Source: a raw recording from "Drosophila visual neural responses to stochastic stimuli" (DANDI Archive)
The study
The authors alter ion channel expression in single cell types of the motion-detection circuit in the optic lobe of living fruit flies, and ask how the timing of excitatory and inhibitory inputs sets the speed tuning of motion detection. Direction-selective T4 cells (light edges) receive excitation from Mi1 and Tm3 and inhibition from Mi4 and CT1.

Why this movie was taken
It is one of many recordings of visual responses, from manipulated and control flies (Mi1_GC6f). This female carries RNAi against the calcium channel cacophony in Mi1 (Mi1_GC6f_CacRNAi). Mi1 neurons express GCaMP6f, which brightens as calcium rises. One two-photon fluorescence panel (930 nm excitation); scale not recorded. The clip is an excerpt (raw frames 3983-4762 of 11576), with 4 raw frames averaged per movie frame: 195 frames, about 0.31 s apart, 0 to 59.69 s, assuming 13 Hz (the series header says 3 Hz, taken to be an error). Averaging hides faster changes. Visual stimuli were used in the session, but what was shown during this clip is not stored. Horizontal stripes or uniform flicker are probably stray stimulus light. Frames appear already motion-corrected, which can leave black margins and jumps; 1 px smoothing, fixed contrast, no bleaching correction. The clip was not chosen for its content and may be uneventful.

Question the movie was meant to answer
How does calcium in Mi1 neurons with cacophony RNAi vary over time during a visual-stimulus session, and where in the field?

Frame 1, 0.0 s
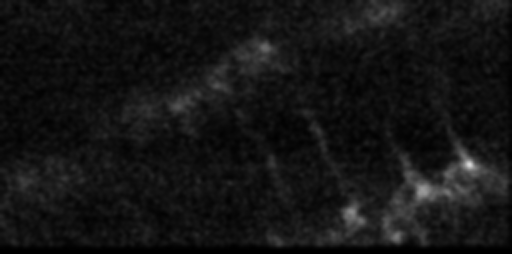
Mi1 neurons repeat once per column across the medulla, each sending a thin neurite through the layers and branching at set depths. In other work, they receive glutamate from L1, which light inhibits; glutamate is itself inhibitory on Mi1, so brightening releases Mi1 and depolarises it. Mi1 then excites T4 in layer M10, largely through graded signals. Cacophony is the pore-forming subunit of the main presynaptic voltage-gated calcium channel, so knocking it down should reduce calcium entry at Mi1 terminals and perhaps alter its timing; this clip alone has no control to show that.

GCaMP6f marks at least four roughly parallel neurites, as expected for neighbouring columns. They run between a dim, patchy band of processes and a brighter meshwork, where two neurites widen into bright nodes. The band and meshwork are probably arbors in different medulla layers, but I cannot assign the layers. The dark gaps in the meshwork are probably unlabelled cells or processes.

Calcium cannot be called high or low yet: brightness also depends on indicator level, the amount of membrane-bound cytoplasm in focus and depth. The bright nodes may simply be thicker processes. This frame is only a baseline, with the stimulus unknown.

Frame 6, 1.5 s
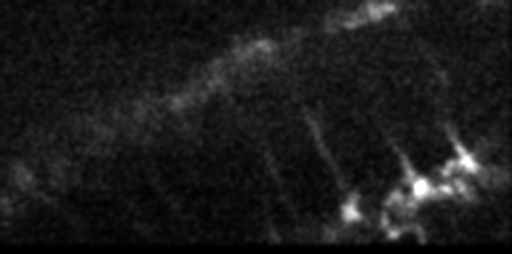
Calcium rises in a subset of neighbouring Mi1 columns, most strongly in the meshwork arbors. GCaMP6f dims until about 0.6 s, recovers by 0.9 s, and by 1.5 s has roughly doubled from its starting level in the two large nodes and the smaller node beside them, with the branches between them also brighter. The adjoining neurites brighten too. In the band, the stretch toward which the outermost neurite runs doubles and the middle gains about half, while the far half and the faintest neurite change much less, so the signal follows particular columns rather than overall illumination. The early dip is less secure, because the tissue shifted around 0.6 s and every labelled structure dimmed at once, but the view at 1.5 s matches the first frame, so focus alone is unlikely to explain the rise.

Local brightening in those columns' visual field, relieving L1 inhibition, could drive this, though the stimulus is unknown. Calcium entry clearly persists despite cacophony RNAi, probably through residual Cacophony or other calcium channels.

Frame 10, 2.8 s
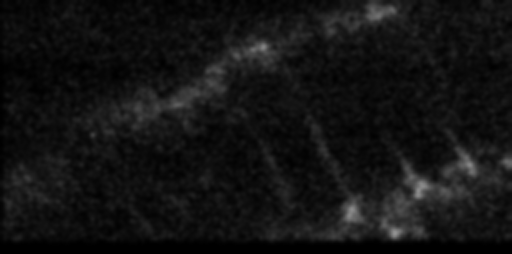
The Mi1 columns that had filled with calcium are now clearing it, and not in step. GCaMP6f falls from 1.8 s in the two outermost nodes and the branches between them, while the neighbouring node stays bright until 2.5 s and drops clearly only by 2.8 s. The stretch of band beyond the outermost neurite also fades, suggesting that the decline spans both ends of the column.

The middle of the band does not follow the nodes: it keeps roughly its 1.5 s brightness until 2.5 s, so the staggered fall is not a uniform loss of light. At 2.8 s every labelled structure, band included, dims together and the meshwork blurs slightly, so a focus change probably contributes to that last step.

Either renewed L1 glutamate or Mi1's own adaptation to steady light could close calcium channels, letting pumps and exchangers remove calcium. The fall lasts over a second, longer than GCaMP6f's usual decay, so calcium itself probably declines gradually. Without a control, that slowness cannot be attributed to cacophony RNAi.

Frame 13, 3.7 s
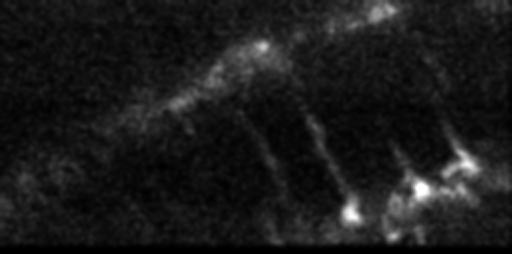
Calcium surges again in the same Mi1 columns, so their terminals can reload about a second after the earlier decline. GCaMP6f is still low at 3.1 s. The central of the three large nodes leads at 3.4 s, then all three nodes, the branches between them and their neurites brighten steeply by 3.7 s. Mi1's graded depolarisation probably reopened calcium channels as L1 inhibition eased, which would fit a second brightening in these columns' visual field, but the stimulus is unknown. Recruitment of the columns together suggests shared visual drive, with the central one only slightly ahead.

The middle of the band and the stretch beyond the outermost neurite brighten too, while the far end, away from the active meshwork, does not. Because active neurites point toward those two stretches, both ends of the same columns may be responding. The meshwork also sharpens, so refocusing after tissue movement probably exaggerates the rise.

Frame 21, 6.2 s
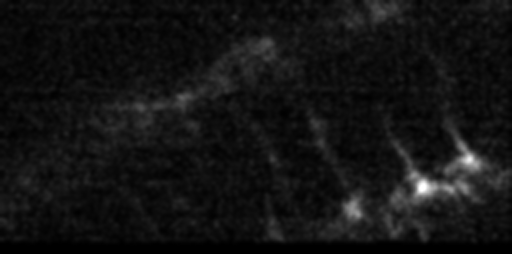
Calcium is now diverging between neighbouring Mi1 columns. All three large nodes dim together at 4.0 s, while the band stays bright, and all three recover by 4.3 s. The central node then stays high; the outermost one eases until 4.9 s and is bright again by 5.8 s. The third column, whose neurite points to the middle of the band, instead keeps fading to 6.2 s.

This split fits retinotopic drive: light in two columns' visual fields could keep L1 inhibition low while the third column's input weakens, although the stimulus is unknown.

The band peaks at 4.3 s and then loses half or more of its signal by 6.2 s, both beside the third neurite and beyond the outermost one. Horizontal stripes appear at 4.6 s, as that loss begins; if they are stray stimulus light, the visual pattern has probably changed. The third column still supports my idea that both ends of a column change together, but the outermost does not, since its node stays fairly bright while the band beyond it dims. Layers may handle calcium differently, but the band's altered outline suggests focus drift too. The abrupt dip at 4.0 s may likewise be partly movement.

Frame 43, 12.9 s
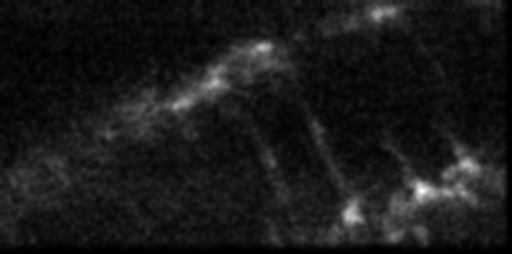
Calcium in the three Mi1 columns realigns, stays high for about three seconds, then collapses together and starts to refill. The third column, fading at 6.2 s, recovers by 6.8 s, so its divergence was brief. All three nodes and their neurites remain bright to 9.8 s, fall steeply from 10.2 s to about a quarter of their plateau level at 11.1 s, and have regained more than half of it by 12.9 s.

The stripes that appeared at 4.6 s are gone by 9.8 s, just before the collapse. If they are stray stimulus light, a change of stimulus that restores L1 inhibition could explain the fall. The average background does not change as they go, so the light may have altered its timing more than its mean level.

The band follows a different course: it is weak throughout the plateau, changes little while the nodes collapse, then brightens from 11.7 s as they refill and by 12.9 s is about twice as bright in its middle. Both ends of a column therefore rise together here but did not hold or fall together. The band may contain arbors of other columns seeing different light, or calcium may be handled differently between layers. The tissue also shifted between 9.8 and 11.4 s, so movement probably deepens the trough.

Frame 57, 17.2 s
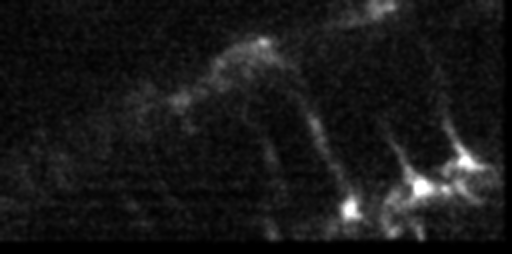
Calcium climbs again in the three Mi1 columns, in two stages. GCaMP6f rises first in the central and outermost nodes, which are high from 13.2 to 14.8 s. These two dip at 15.1 s, when the tissue also shifts, so that pause is uncertain. The third node instead keeps rising from 14.8 s and is near its peak by 16.0 s; the others catch up, and all three are bright at 17.2 s along with their lower neurites. Renewed release from L1 inhibition across these columns would fit.

Horizontal stripes return at 14.8 s, ten seconds after they first appeared. With them the background becomes steadier from frame to frame, though no brighter on average, so the stimulus may have switched from fluctuating to steadier light. The third column's rise begins with that switch.

The band builds alongside the first stage, then fades once the stripes return, as it did after 4.6 s; its far half and the faint fourth neurite weaken too. Arbors of other columns losing visual drive, or layer-specific calcium handling, could explain why band and nodes part company only at the switch. A tilt in focus remains possible, because the stretch beside the third neurite dims while that column's node brightens.

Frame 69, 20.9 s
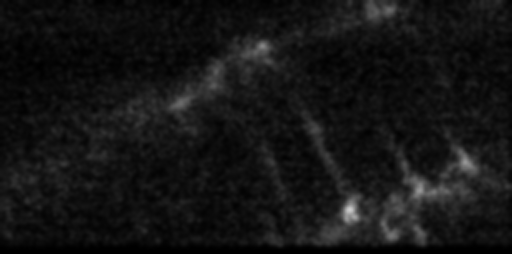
Calcium stays high in the three Mi1 columns until about 20.3 s, their longest elevated period so far, then appears to collapse within 0.6 s. The plateau is uneven: at 19.1 s the third and outermost nodes dim more than the central one, and all three are bright again by 20.3 s. Prolonged release from L1 inhibition would fit, with residual Cacophony or other channels sustaining calcium entry.

The stripes fade out between 19.4 and 20.0 s, so the collapse again follows their end by about a second or less, as it did near 10 s. If they are stray stimulus light, a repeating change of stimulus may be returning L1 glutamate to these columns.

By 20.9 s GCaMP6f is much weaker in the central and outermost nodes and their linking branches, but the third node keeps more signal. The band, faded until 19.4 s, brightens sharply at 20.0 to 20.3 s while the nodes are still high, doubling beyond the outermost neurite, then dims with them at 20.9 s and changes outline. Band and nodes therefore do not simply oppose each other. All structures drop together at 20.9 s except the fourth neurite, so tissue probably moved through focus, making the loss look larger and faster than the calcium decline.

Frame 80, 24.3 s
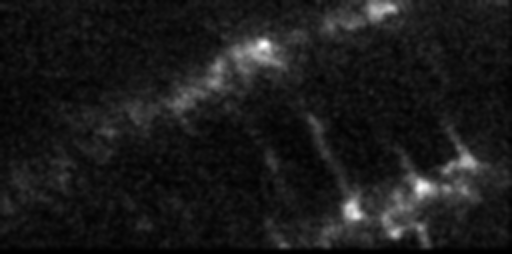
Calcium in the three Mi1 columns falls further, stays low for about a second and a half in the central and outermost ones, then refills quickly. GCaMP6f is weak in all three nodes and their linking branches by 22.2 s. The third node recovers partly at 22.5 to 22.8 s, weakens again at 23.1 s and leads the refill at 23.4 s; all three brighten steeply by 23.7 s and, after a brief dip, more by 24.3 s. At 22.8 s the central and outermost nodes are still recognisable yet dim, so the decline that began at 20.9 s was probably real, not just the focus shift I emphasised. A return and then release of L1 inhibition would fit, though the stimulus is unknown.

The middle of the band starts earlier than these two nodes: it rises from 22.5 s and has about doubled by 23.4 s. The stretch beyond the outermost neurite brightens with the nodes. The band therefore leads or joins the refill rather than opposing it, perhaps because its arbors belong to columns that regain visual drive sooner. The faint fourth neurite stays traceable with no clear change. Tissue shifts, which briefly expose a bright process at the field's edge, mean focus may exaggerate these changes.

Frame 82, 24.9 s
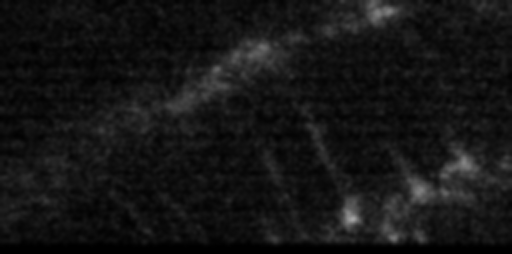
Calcium in the three Mi1 columns probably begins to fall again after a high phase of only about a second, but tissue movement makes the size of the drop uncertain. GCaMP6f drops first and most steeply in the central node by 24.6 s, with the third node also dimmer. By 24.9 s all three nodes, their linking branches and the band are weaker. Returning L1 inhibition could close calcium channels in both layers, and 0.6 s is long enough for GCaMP6f to report much of such a decline.

Stripes return at 24.6 to 24.9 s, again ten seconds after their last appearance, and the band fades as they do, as it did after 4.6 and 14.8 s. If they are stray stimulus light, the band's arbors may be losing drive at a repeated change of stimulus. The nodes' fall is not part of that pattern, since they stayed high or recovered after the earlier two.

Movement through focus is the main alternative: the nodes blur, the outermost neurite shortens, and thin neurites, probably from other columns, emerge beyond the fourth.

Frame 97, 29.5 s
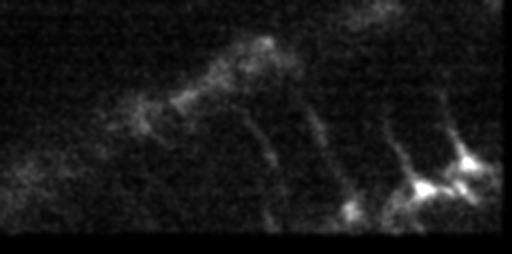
Calcium swings widely and unevenly in the Mi1 columns before surging in two of them. All three nodes rebound at 25.5 s, so the fall at 24.9 s was brief. The third and outermost nodes are high again at 26.2 s; the outermost then peaks alone at 26.8 s, as bright as at 29.5 s, when the central node has little more than half its later signal. From about 27.4 to 28.9 s all three mostly sit at a middling level, with the central one slightly ahead at 28.0 s. Separate visual drive to each column would fit, although a small shift and blur accompany the 26.8 s peak.

Between 29.2 and 29.5 s the central and outermost nodes, their neurites and linking branches brighten steeply, while the third node gains little. Such selectivity fits local release from L1 inhibition in two columns' visual fields. The neurites also become visible over longer stretches, so a better focal plane may exaggerate the surge.

Stripes persist from 24.9 to 29.5 s, so whatever stimulus they mark does not by itself hold these columns high. The band is weakest from about 25.8 to 27.7 s, then its middle and far half strengthen while the stripes continue; the stretch beyond the outermost neurite is weaker than at 24.9 s even as that column's node peaks.

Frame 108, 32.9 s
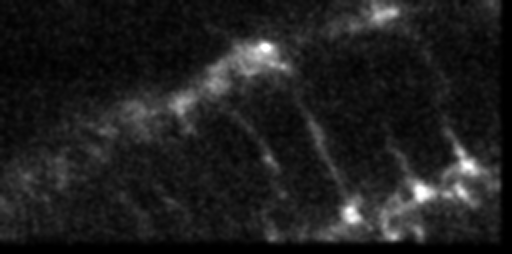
Calcium now rises across meshwork and band together, instead of collapsing. The central and outermost nodes ease after 29.5 s, are high again from 30.5 to 31.7 s, dip at 32.6 s and are back up at 32.9 s. The third node climbs gradually from 29.8 s, with its clearest steps at 32.6 and 32.9 s. Release from L1 inhibition spreading over many columns would fit, though the stimulus is unknown.

The stripes disappear after 29.5 s. Node calcium fell within about a second when they ended near 9.8 and 20 s, but not this time, so the end of that stimulus does not always silence these columns. Their response may depend on what follows it, or on the fly's internal state.

The band's middle nearly doubles between 29.5 and 32.9 s, the stretch beyond the outermost neurite more than doubles, and the far half and fourth neurite brighten as well. The third neurite can now be followed almost continuously to the middle of the band, which favours both ends of this column sharing a rise. The outermost neurite also becomes traceable nearly to the band, and thin neurites emerge beyond the fourth, so a changed focal plane probably accounts for some of the gain, though not for the steady brightness of the nodes.

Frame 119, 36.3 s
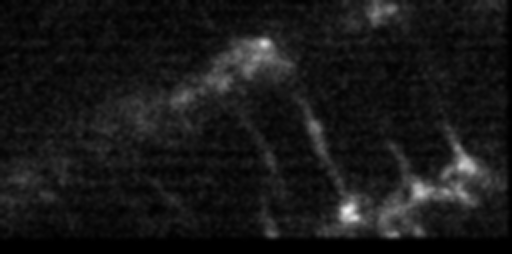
Calcium peaks across meshwork and band at 34.8 s, then drops in both, and the band of Mi1 arbors loses more. At 35.1 s all three nodes fall by about a fifth and the band by about a quarter. The nodes then waver: the outermost is bright again at 35.7 s, and it and the central node are clearly weaker only at 36.3 s, while the third stays bright throughout, as does its neurite. GCaMP6f in the band keeps falling overall, to about two-thirds in its middle and half beyond the outermost neurite by 36.3 s, so the rise it shared with the third column does not extend to a shared fall.

Stripes return at 34.8 to 35.1 s, keeping the ten-second spacing, and the band has faded after each return: 4.6, 14.8, 24.9 s and now. If they are stray stimulus light, a repeated change of stimulus, probably to steadier light, withdraws drive from the band's arbors, with layer-specific calcium handling or a different field of view keeping the nodes higher. The band largely keeps its outline, which argues against a large focus shift, but the shared first drop and the loss of the outermost neurite's upper stretch mean a tilt may contribute.

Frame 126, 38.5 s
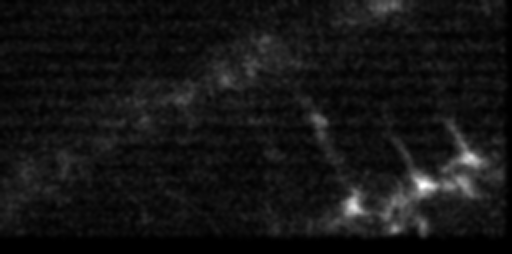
Calcium rebounds in the central and outermost Mi1 columns while the band of arbors keeps losing it. GCaMP6f jumps in the central node and its linking branches by 36.6 s, and the outermost node is also brighter by 36.9 s; the third node changes much less. Both rebounding nodes are bright again at 37.8 s, drop sharply at 38.2 s and partly recover by 38.5 s. Renewed release from L1 inhibition in these two columns would fit the rise, though the stimulus is unknown. The 38.2 s dip is so brief, and spans so many processes, that movement through focus probably contributes. The quick rebound also makes the decline I described at 36.3 s look like a short dip, perhaps partly movement.

The band fades more gradually, and the fourth neurite almost disappears with it. This extends the split between band and meshwork, consistent with other columns losing drive or layers handling calcium differently. However, the third neurite's upper stretch also weakens, so a slow tilt in focus remains possible.

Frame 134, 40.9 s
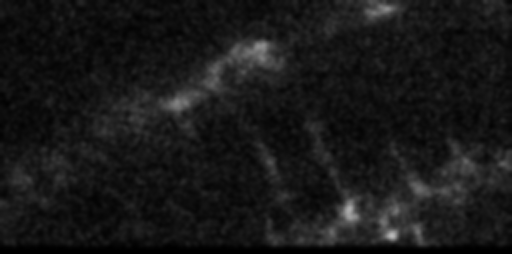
Calcium drops in the three Mi1 columns after a last peak, while the band of arbors regains signal. GCaMP6f is high in all three nodes at 39.4 s, highest in the central one, eases by 40.0 s, then falls steeply by 40.6 s in nodes, neurites and linking branches. By 40.9 s the third node partly recovers, but the central and outermost ones stay dim.

The horizontal stripes fade out at about 39.4 s, roughly a second before the fall. They have appeared every ten seconds for about five seconds, and node calcium fell soon after they ended near 10 and 20 s as well, though not near 30 s. A repeating stimulus is therefore likely, and the return of L1 inhibition at the end of the striped part is plausible but not inevitable.

The band starts to regain signal at 40.0 s, before the nodes reach their low, fitting a response to the same change. Movement also contributes: every structure dims at 40.6 s, and as at 20.9 s the band then takes a different outline and the fourth neurite becomes clearer, so a tilt in focus probably exaggerates both the loss and the band's gain. The third node's separate recovery still suggests some column-specific calcium change.

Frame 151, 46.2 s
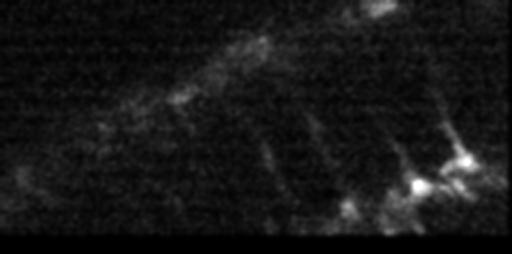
Calcium in the central and outermost Mi1 columns makes a partial recovery, ebbs again, then surges while the third column stays out of step. GCaMP6f rises modestly in both nodes at 41.8 s and sinks to its low point at 44.3 to 44.6 s. It then more than doubles in both nodes within one frame, at 44.9 s, spreads through lower neurites and linking branches by 45.2 s, and is higher still at 46.2 s. The third node, mostly brighter than both until then, stays moderate throughout the surge.

The surge coincides with returning horizontal stripes, again ten seconds after the last onset, so the repeat I suggested at 40.9 s holds. The average background is no higher with the stripes, only steadier, so a brighter screen is not the simplest reading; a switch from fluctuating to steadier light could release these two columns from L1 inhibition.

The band's middle is strongest at about 43.7 to 44.0 s and fades as the nodes surge, as it has at every stripe onset, so its arbors may lose drive or handle calcium differently. The stretch beyond the outermost neurite first brightens with that node at 44.9 s, then weakens. Tissue also shifts between 44.3 and 45.2 s, so focus probably exaggerates the opposition.

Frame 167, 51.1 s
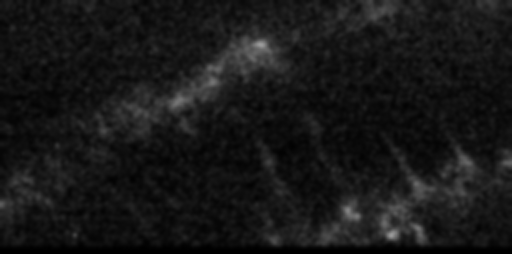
Calcium stays high in the central and outermost Mi1 columns for about four seconds, interrupted by brief dips, then collapses. GCaMP6f drops at 46.8 s, rebounds, eases at 47.7 s and recovers to a strong peak at 49.5 s in nodes, lower neurites and linking branches. By 50.2 s all have dropped sharply, and they are lower still at 51.1 s, at about a third of that peak. The third node also peaks at 49.5 s but loses much less. The 46.8 s drop lasts one or two frames and spans both columns, so movement probably contributes.

The stripes are gone by 49.8 s, and the collapse follows within half a second, as near 10, 20 and 40 s; the end of the stripes near 30 s remains the exception. If they are stray stimulus light, a repeating change from steadier to fluctuating light that restores L1 inhibition would fit, because the average background does not fall.

The band and fourth neurite, weak during the plateau, recover as the nodes fall, the middle of the band strengthening mainly by 51.1 s. A process also enters at the field's edge, so tissue movement again probably exaggerates both changes.

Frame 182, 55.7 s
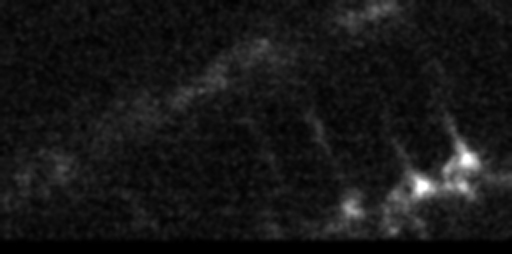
Calcium in the central and outermost Mi1 columns stays low for about four seconds, then refills in little more than one. GCaMP6f fades further in both nodes and their linking branches to a low at 53.8 s; the third node brightens briefly at 51.4 to 51.7 s before it also sinks. Blurring and a bright process intermittently entering at the field's edge mean movement probably deepens this trough. Both main nodes begin to rise at 54.5 s, the central one ahead, and by 55.7 s they and the branches are far brighter. The third node ends with a smaller rise.

Horizontal stripes are clear from 54.8 s, ten seconds after their last onset, so the surge and the stimulus change again nearly coincide, although the first rise in the nodes comes one frame earlier. If the stripes are stray stimulus light, a repeated switch to steadier light releasing these columns from L1 inhibition fits.

The middle of the band is still strong and similar in outline at 54.8 s, so a focus shift alone is unlikely to explain the onset. It fades from 55.1 s and has lost about half its signal by 55.4 s, after the nodes begin to rise: those arbors may lose drive later or handle calcium differently, with tissue tilt contributing.

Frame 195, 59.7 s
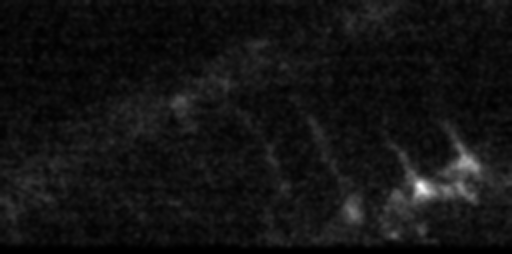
Calcium probably stays raised in the central and outermost Mi1 columns to the end of the clip, beneath two sharp interruptions. GCaMP6f drops in all three nodes at 56.3 s, rebuilds at 56.6 to 57.8 s, drops again at 58.5 s and is strong in the central and outermost nodes at 59.1 s. GCaMP6f could follow such swings, but both drops last a frame or two and dim nearly every labelled structure, with a tissue shift at 56.3 s and blurring at 58.5 s, so movement through focus is likely. At 59.7 s the central node remains bright while the outermost weakens, a difference too brief to separate from tilt.

The band stays weak and ends at its dimmest, as in earlier striped periods. Stripes continue through dim and bright moments alike, so they mark a stretch of stimulus rather than each calcium rise. Six such stretches have now begun ten seconds apart, so a repeating stimulus is likely even though the clip ends before the next change. Mi1 still shows repeated calcium rises despite cacophony RNAi; without controls matched for stimulus, this does not measure the knockdown's effect.

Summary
Mi1 neurons carry signals through the medulla column by column: in other work, light silences L1, relieving its glutamatergic inhibition of Mi1, which depolarises and excites T4. Here GCaMP6f reports repeated calcium rises in three Mi1 columns, strongest in the meshwork nodes, lower neurites and linking branches. Early rises at 1.5 and 3.7 s were short. Longer high phases came at about 6.8–9.8, 13.2–20.3, 29.5–39.4 and 44.9–49.5 s, each with dips, and briefer ones near 24.3, 25.5 and 26.8 s. Signal collapsed by 10.8, 20.9, 40.6 and 50.2 s, and refilled from 54.5 s to a high, interrupted ending.

Stripes, probably stray stimulus light, were present for about five of every ten seconds, starting near 4.6, 14.8, 24.6, 34.8, 44.8 and 54.8 s. The background was steadier with them but no brighter, so the stimulus probably alternated between fluctuating and steadier light. The middle of the band faded after every onset. The nodes fell within about a second of the stripes ending four times out of five; near 30 s they stayed high and the whole field brightened. Brain position also shifted on this cycle, so movement exaggerated many changes, and the stimulus itself is not recorded.

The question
The movie answers it partly. Mi1 calcium keeps rising and falling despite cacophony RNAi, over about one to several seconds, mainly in the central and outermost meshwork nodes, where signal above background ranges about fivefold. Their rises at 1.5, 29.5, 44.9–46.2 and 54.5–55.7 s, and the falls at 40.6–40.9 and 50.2–51.1 s, show this best. The third column is weaker from about 42 s, and the band follows a different course. Comparable peaks early and late give no sign of simple bleaching in the two main nodes. Absolute calcium, faster responses and the knockdown's effect cannot be read without a structural marker, stimulus times and matched controls.

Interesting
First, calcium follows a ten-second stimulus cycle. Confidence in the cycle is high, and in its link to the band moderate to high. Its link to the nodes is moderate: they broke the pattern near 30 s and swung strongly within epochs. In another RNAi fly, nodes varied several-fold before stimulus light appeared, so some swings may be spontaneous. Aligning the traces to stored stimulus times, with recordings in darkness, would separate these.

Second, the middle of the band was on average stronger during fluctuating light, and the nodes during steadier light, even among frames at similar tissue positions. In one control fly from the same dataset, arbors in both layers rose together during fluctuating light. Separate columns seeing different light, layer-specific calcium handling, or tilt could explain the split here; one fly cannot assign it to the knockdown. Confidence is low to moderate. Volumetric imaging of single labelled Mi1 cells, with a calcium-insensitive red marker, would separate these explanations.

Third, the third column gained little while its neighbours surged at 29.5 and 44.9–46.2 s. It may view another part of the stimulus, or differ in calcium channels or knockdown strength. Confidence that it differs is moderate; the cause is unknown. Receptive-field mapping followed by full-field flashes would test this.

